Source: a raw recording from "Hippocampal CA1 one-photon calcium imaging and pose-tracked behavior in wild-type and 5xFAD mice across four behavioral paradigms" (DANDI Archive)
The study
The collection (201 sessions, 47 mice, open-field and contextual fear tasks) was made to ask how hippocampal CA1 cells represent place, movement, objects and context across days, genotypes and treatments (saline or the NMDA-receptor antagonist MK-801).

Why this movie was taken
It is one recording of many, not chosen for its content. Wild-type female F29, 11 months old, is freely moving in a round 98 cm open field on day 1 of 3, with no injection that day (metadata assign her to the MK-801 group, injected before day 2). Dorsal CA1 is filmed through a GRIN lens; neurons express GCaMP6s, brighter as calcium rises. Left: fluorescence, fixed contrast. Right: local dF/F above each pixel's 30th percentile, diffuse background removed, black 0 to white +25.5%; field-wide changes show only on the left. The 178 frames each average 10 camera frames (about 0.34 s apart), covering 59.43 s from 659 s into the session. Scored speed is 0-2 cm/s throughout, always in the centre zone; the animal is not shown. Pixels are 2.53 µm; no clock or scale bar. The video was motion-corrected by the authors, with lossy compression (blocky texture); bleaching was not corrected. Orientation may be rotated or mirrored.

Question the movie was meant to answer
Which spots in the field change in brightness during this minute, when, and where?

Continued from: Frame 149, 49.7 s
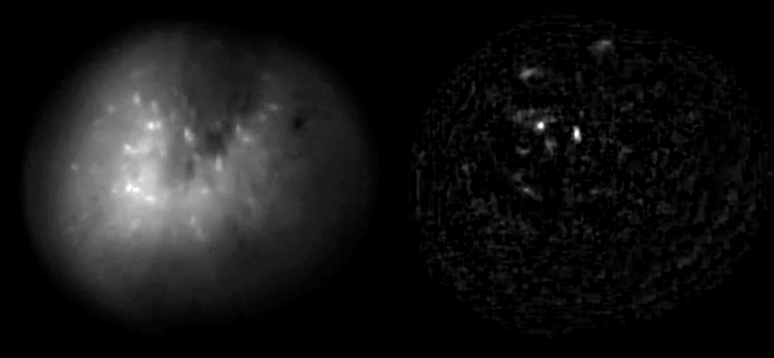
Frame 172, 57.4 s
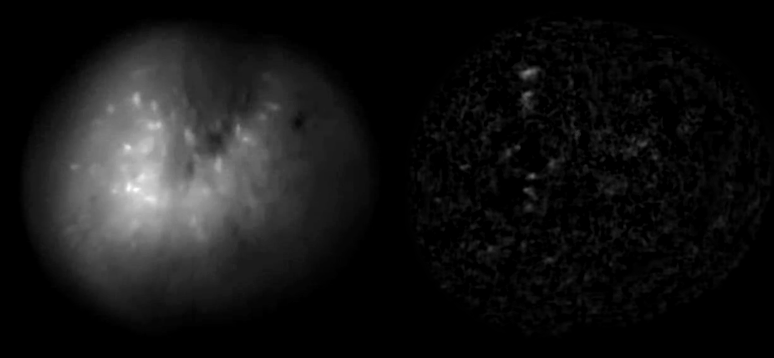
CA1 activity moves down the bright cluster and then quiets, as calcium clearance overtakes a series of brief bursts. The upper neuron has faded by 52.4 s, when touching spots beside it and a compact cell below, at the site of the lower elongated spot of 21 s, have switched on. A lower cluster site peaks near 53.4 s. Between 54.1 and 54.4 s a neuron on the cluster's gap side jumps to near the dF/F ceiling, and it has largely faded by 57.4 s. This relay suggests changing inputs to neighbouring neurons, although ripples cannot be identified here.

The refiring neuron below the narrow cell recovers nearly to baseline about 10 s after its 44 s burst. Its decline pauses at 49.4-50.7 s, as a few extra spikes would cause, but no new jump appears. Across the gap, a broad source grows from 54.7 to 56.1 s and then fades, probably out-of-focus cells or processes.

The broad source above the cluster persists to 57.4 s, waxing and waning every few seconds and strongest near 54.5 s. Repeated firing would explain those swings better than a slow focus shift. A patch beneath it comes up from 56.7 s, at the place where a cluster-edge spot fired at 5.7 s, so that cell may be active again.

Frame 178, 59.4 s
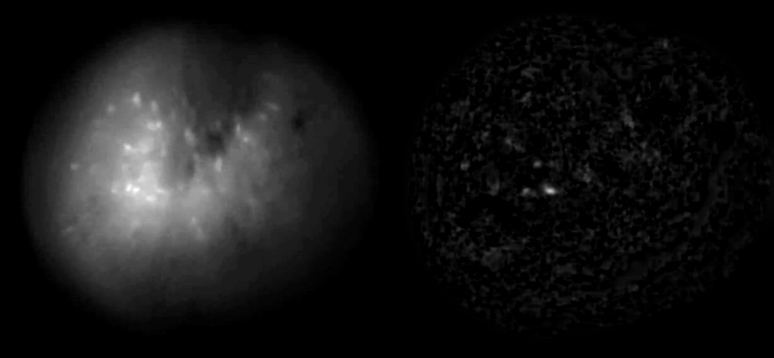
A neuron low in the bright cluster, on its gap side, fires a fresh burst as cells higher up clear calcium. Its GCaMP6s signal jumps between 58.1 and 58.4 s, with a matching rise in raw fluorescence, stays high through 59.1 s and eases by 59.4 s. It lies roughly 30 µm from the elongated site active at 36.6 s and farther from the 21 s sites, so it is probably a neuron that had not fired strongly before in this minute. A weakly raised neighbour holds its level, and a small spot above switches on at 58.8 s, probably another cell recruited slightly later.

The broad source above the cluster fades by 59.1 s, and the patch beneath it dims only slightly, so the two probably have separate origins. A hazy source at the field's upper edge peaks near 58.4 s, perhaps sharing input with the new burst.

Over the minute, sparse bursts rotated among subsets of cells, several of which fired repeatedly, with occasional near-coincident groups. Ripples or other shared input could explain those groups, but so could chance overlap, and only an electrical recording could identify ripples.

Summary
In resting CA1, changing subsets of neurons fire brief bursts. Calcium entering with spikes binds GCaMP6s, then pumps and exchangers clear it, so each flash outlasts its firing. At 0.7-1.3 s, neurons beside the dark gap and across it led. A neuron just below the narrow cell then fired at 5.7 s and more strongly at 9.7 s, and took about 9 s to fall below the display ceiling. Activity moved into the bright cluster at 11-15 s. Several cluster sites rose together at 21.2-21.5 s, and cluster and below-gap sites at 33.2-33.9 s, while other recently active cells did not join. The lone cell fired again at 23.8 s. From 36 s, neighbouring cluster cells mostly fired in succession. At 44.0-44.7 s the refiring neuron burst a third time and the narrow cell above it briefly followed. A lower cluster cell ended the minute with a burst at 58.4 s. Sharp-wave ripples could explain the group events, but no electrical recording tests this, and independent firing at these rates would produce groups this large about as often by chance.

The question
The movie answers this largely. Timing and place are clear for the strongest spots: the narrow and lone cells (0.7-2.7 s), the refiring neuron (5.7, 9.7 and 44.0 s), the cluster pair (11.4 and 13.8 s), the cluster group (21.2-21.5 s), the lone cell (23.8 s), the haloed source below the gap (30.9-32.9 s), the below-gap and cluster group (33.2-33.9 s), the cluster's upper-edge neuron (35.9 s), the upper cluster (40-43 s, 47-49 s), the gap-side cluster neuron (54.4 s) and the lower cluster (58.4-59.1 s). Many of these jumps also appear in raw fluorescence. Weak or hazy spots that arrive with texture changes, as at 38.3 and 42.6 s, are uncertain. The whole field also brightened by about a quarter at 34-36.6 s, from diffuse calcium, blood volume or illumination. Clipping hides peaks, overlapping sources blur cell identity, and the sensor is too slow to order spikes. Behavioural meaning remains open.

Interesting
First, one upper cluster cell fired again and again, near 34, 37.6, 40.3, 42, 45 and 47 s, at the same position within about 3 µm, while the mouse stayed still. CA1 place cells can keep encoding location during immobility (PMC13400744), so it could represent the resting place; my confidence is low. Mapping its firing over the rest of the session, when the mouse moves, would test this.

Second, calcium recovered slowly and at a different rate in each cell: contrast halved in about 3.4 s in the narrow cell, 5-6 s in the refiring neuron and 7-8 s in the lone cell, with similar values when the last two fired again. The differences are clear; their cause is not. Continued spiking, slow clearance, strong calcium buffering by the sensor or overlapping cells could explain them. Spike recordings alongside imaging would separate these, and younger mice would test an age effect.

Third, partners changed from burst to burst. The two members of the 11-15 s cluster pair fired more than a second apart at 21-22.5 s, and the narrow and refiring cells, separate in the first ten seconds, fired within about half a second at 44 s. Shifting shared input is plausible, but chance could mimic it. Comparing coincidences over the whole session with time-shuffled data, and recording local field potential, would test this.

